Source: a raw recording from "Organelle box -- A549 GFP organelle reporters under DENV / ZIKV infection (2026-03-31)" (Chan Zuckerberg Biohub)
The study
Live A549 human lung adenocarcinoma cells, each well carrying one GFP-tagged organelle marker, were imaged in 3D every 6 h on a spinning-disk confocal, in two uninfected wells, one Dengue-virus well and one Zika-virus well per marker. The collection allows organelles and cell shape to be compared with and without infection.

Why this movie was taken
It is one of 17 uninfected control fields for this marker (wells A3 and B3), here from well B3. Two grey panels show the same field. Left: GFP-tagged EEA1, a marker for early endosomes, as a maximum projection that may not span the whole cell depth, reduced in size, gamma 0.7, fixed contrast; the brightest parts can saturate. Right: label-free phase, one plane, reconstructed from brightfield. 0.352 µm per pixel. Only 4 frames, at 0, 6, 12 and 18 h after the first frame, so cells can move, divide or detach unseen between frames. No virus was added to this well. No correction for bleaching, drift or focus. Fields of one well may overlap and are not independent replicates. The field was not chosen for what it shows and may be uneventful.

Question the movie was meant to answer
Without virus, do the EEA1 signal, cell shape and cell coverage change over 18 h, and if so, how?

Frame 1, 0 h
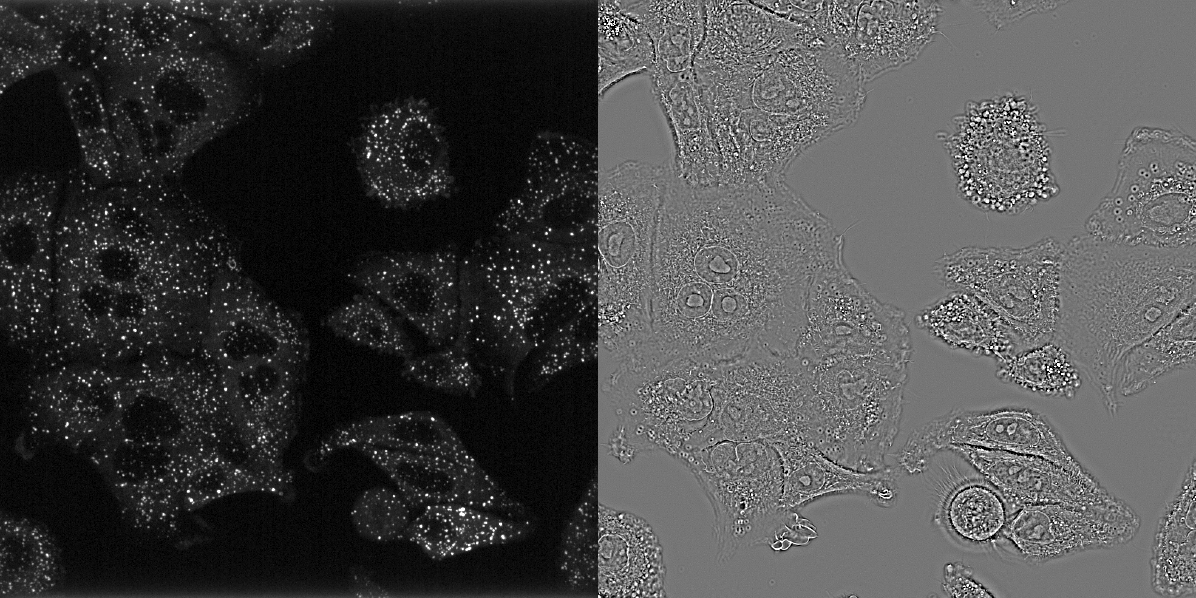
A549 cells, a lung epithelial tumour line, are sorting internalised cargo through early endosomes that EEA1-GFP marks. From other work, EEA1 is recruited from the cytosol by Rab5-GTP and the lipid PI3P, and tethers incoming vesicles so that they fuse. Cargo then recycles or moves on toward lysosomes. Whether each EEA1 endosome is itself a passing stage is debated: in one model it matures and loses EEA1, while work in HeLa and A549 cells favours a longer-lived EEA1 compartment that cargo vesicles join and leave (PMC7194439). Dengue and Zika enter by endocytosis; this virus-free well shows how far the compartment and the cells drift on their own.

At the start, the cells hold many separate EEA1 endosomes throughout the cytoplasm, over a dim haze that is probably unbound cytosolic EEA1. Nuclei stand out as darker areas; spots over them probably lie above or below in the projection. One ring, nearly 3 µm across, near the edge of the large island suggests an enlarged endosome or macropinosome.

Most cells are flat and spread in cohesive islands covering nearly two thirds of the field, with bare substrate between them for growth or migration. One broad territory contains three nuclei, possibly a multinucleate cell. A lone cell is packed with refractile granules, perhaps lipid droplets or vacuoles, and has a spiky margin. Another is spherical, with radiating retraction fibres and about 20 EEA1 spots in a stronger haze than its neighbours', consistent with mitosis, though without a DNA label detachment remains possible.

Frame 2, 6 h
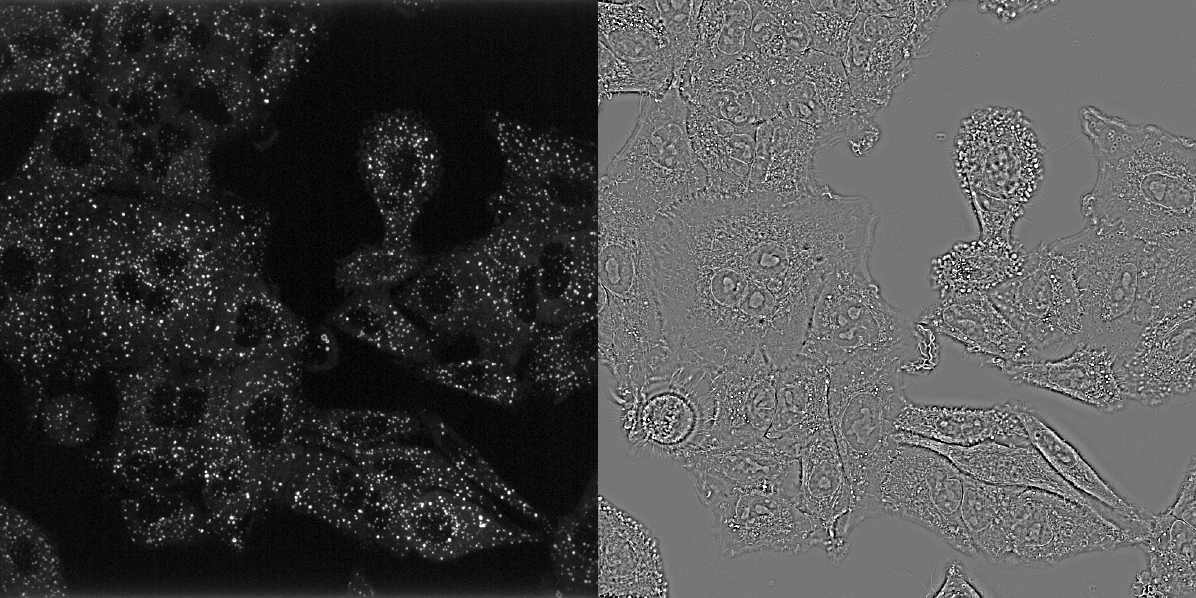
Over these 6 h the A549 cells spread over more substrate, from nearly two thirds to nearly three quarters of the field, while across the field their early endosomes stayed much the same: EEA1 still marks many scattered spots, about 70 per 1000 µm² of cell, over a dim cytosolic haze. Individual endosomes cannot be followed across this gap, so the stability could reflect turnover in balance or a long-lived compartment. The three-nucleus cell is an exception: the spots around its nuclei are about a third brighter than at 0 h, though no more densely packed, perhaps because each carries more EEA1.

The large island and the lower cell group now touch, narrowing the bare substrate between them. The granular lone cell has lost its spiky, spread outline and become tadpole-shaped, its tail reaching the neighbouring group; it is evidently alive and motile. The three clustered nuclei have stayed together in one territory, strengthening the multinucleate reading. In the right-hand group, two closely apposed nuclei stand where one was evident, either new daughters, a binucleate cell or overlapping neighbours.

The earlier round cell is gone and its group appears to hold more flat cells, which fits division, though none was seen. Another cell has rounded at the island's left edge, with retraction fibres, probably entering or in mitosis; it keeps about 25 EEA1 spots over a slightly raised haze. Ring-shaped EEA1 structures sit in a thin, curled protrusion facing the gap, probably macropinosomes formed by ruffling.

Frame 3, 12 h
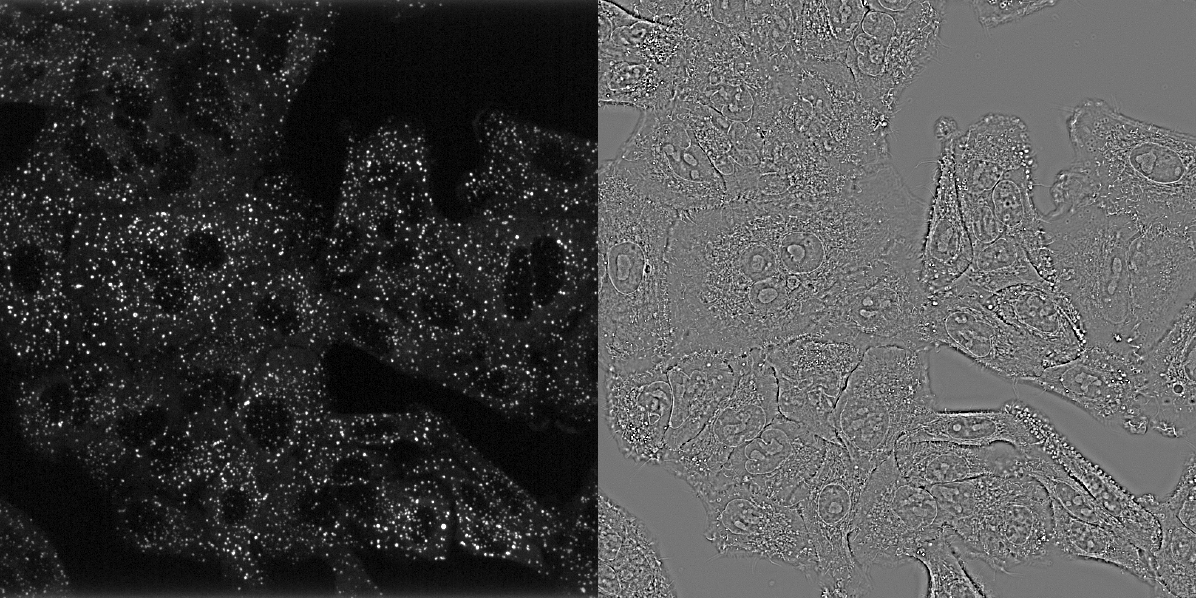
The A549 cells are closing the sheet by migrating and adding cells, now covering about four fifths of the field, while the early endosome compartment as a whole holds steady. The large island has met the right-hand group beside the three-nucleus cell, leaving a wedge of bare substrate below the new contact. The broad lamella of that cell now reaches toward the junction, and its three nuclei remain together. Its perinuclear endosomes have brightened again, to about 1.6 times their level at 0 h, and those farther out in its cytoplasm have become more numerous, so its EEA1 gradient from nuclei to margin is shallower. The curled protrusion with ring-shaped EEA1 structures is gone, so it was transient, as ruffles and macropinosomes usually are.

The tadpole-shaped cell is no longer recognisable. Several flatter cells with granular margins occupy its place, through respreading, division or migration of neighbours. Flat cells also replace the rounded one at the left edge, consistent with completed mitosis. The two apposed nuclei in the right-hand group are still side by side, about 12 µm apart, and a granular line that may be a cell border now runs between them, favouring neighbouring cells over a binucleate one.

EEA1 elsewhere still marks dispersed spots over a similar cytosolic haze, without obvious clustering, so the changes in cell contacts and shape have not visibly reorganised the compartment across the field.

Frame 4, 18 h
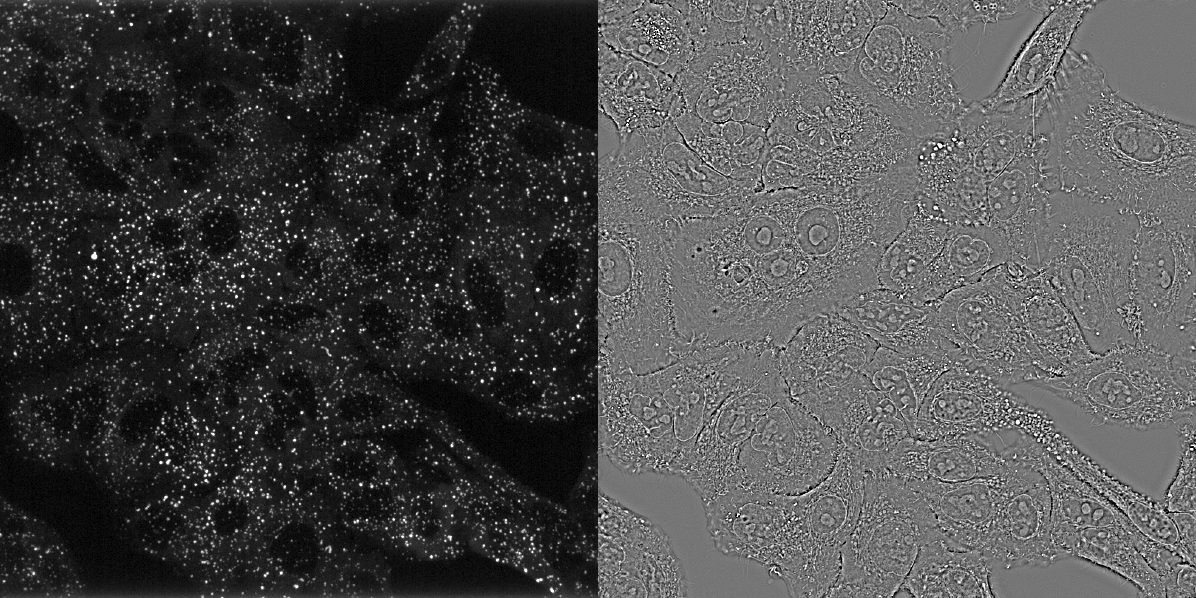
The A549 cells have merged into a nearly continuous sheet covering about nine tenths of the field. The field now holds roughly 47 nuclei against about 33 at 0 h, an increase in step with the covered area, so more cells, through division or entry from outside the view, account for the closure rather than greater spreading per cell; migration places them in the gaps. The narrow finger of cells that projected into the bare substrate has broadened and joined the large island, and cells have filled much of the wedge below. Bare areas persist at the sheet's edges, and a thin spindle-shaped cell now spans one of them. A cell at the new junction carries refractile vesicles, possibly lipid droplets or vacuoles.

The two apposed nuclei in the right-hand group now lie about 26 µm apart with a visible border between them, favouring separate cells, possibly daughters, over a binucleate one. The three-nucleus cell persists, its perinuclear endosomes now about 1.7 times as bright as at 0 h.

EEA1 still marks scattered endosomes. Those in the former finger are about as densely packed as before and perhaps somewhat dimmer, now matching the rest of the sheet; field-wide brightness has not fallen, so general bleaching is an unlikely cause. One wavy EEA1 structure, nearly 5 µm long, may be a tubule or a moving endosome. Over 18 h without virus, cell coverage and shape change markedly, while early endosomes remain dispersed without sustained clustering or enlargement across the field.

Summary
A549 cells take in fluid and receptors into early endosomes. From other work, Rab5-GTP and PI3P recruit EEA1 there to tether membranes before cargo recycles or moves toward lysosomes. The lasting population of separate EEA1 spots may reflect continual turnover or a long-lived compartment that cargo passes through, as proposed from HeLa and A549 cells (PMC7194439); 6 h gaps cannot tell these apart.

At 0 h, flat islands were separated by bare substrate, beside a granular lone cell and a round, probably mitotic cell. By 6 h, the large island had met the lower group, the granular cell had become tadpole-shaped, a second round cell had appeared at the island's left edge, and two apposed nuclei had appeared in the right-hand group. By 12 h, the island had reached the right-hand group, flat cells had replaced that round cell, and a multicellular finger stood where the tadpole had been. By 18 h, the finger had broadened and joined a nearly continuous sheet, and the apposed nuclei had separated into evidently different cells. Nuclei rose in step with covered area, so added cells, probably from division with some entry from outside, together with migration, account for the closure. EEA1 endosomes stayed dispersed throughout.

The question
The movie answers it in large part. Cell coverage clearly rises, from about 63% at 0 h to 72%, 82% and 91% of the field, while nuclei rise from about 33 to 47, leaving the area per nucleus about the same. Individual cells round, elongate and flatten, although most cells are flat in every frame. EEA1 shows no field-wide collapse, clustering or sustained enlargement: spots number about 70 to 77 per 1000 µm² of cell, with unchanged median brightness and little change in width, so general bleaching or loss of focus is not evident. Two other uninfected fields, one in the other well, also gained coverage with little net change in spot density or brightness. That small rise in density may not be biological, since projection depth is incomplete. Turnover and division are not resolved at 6 h intervals. These notes make no comparison with infected wells.

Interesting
1. The rounded cell at 0 h has hazier EEA1 than most flat cells; the one at 6 h is only slightly hazier. Each shows about 20 to 25 spots, against roughly 60 per nucleus across the field at 0 h, though spots per area match their neighbours'. Mitotic cells may release some EEA1 from endosomes: other work reports reduced PI3P in mitosis, with Cdk1 phosphorylating and inhibiting the PI3P-making kinase Vps34 (PMC7282624). Low confidence, since rounding thickens the haze and moves endosomes out of the imaged depth. Test with a DNA label, a PI3P probe and full-depth stacks every few minutes.

2. The three-nucleus cell persists for 18 h, and the EEA1 spots around its nuclei brighten step by step to about 1.7 times their starting level, while those of the field and three other followed cells show no comparable rise. It may be a multinucleate cell from failed cytokinesis or fusion whose endosomes grow or load more EEA1. Its endosomes are densest near the nuclei in every frame, most steeply at 0 and 6 h, but the haze falls off too, so a thin lamella could explain that. Moderately confident of multinucleation and brightening, not of cause; local thickness or height could contribute. Test with membrane and microtubule labels, normalising spots to local volume in full stacks.

3. The granular lone cell becomes tadpole-shaped by 6 h, and flatter cells with granular margins occupy its place by 12 h. It may have recovered from stress or poor attachment, then divided. Low confidence, as its lineage is lost. Test by frequent tracking with lipid-droplet, lysosome and viability dyes.

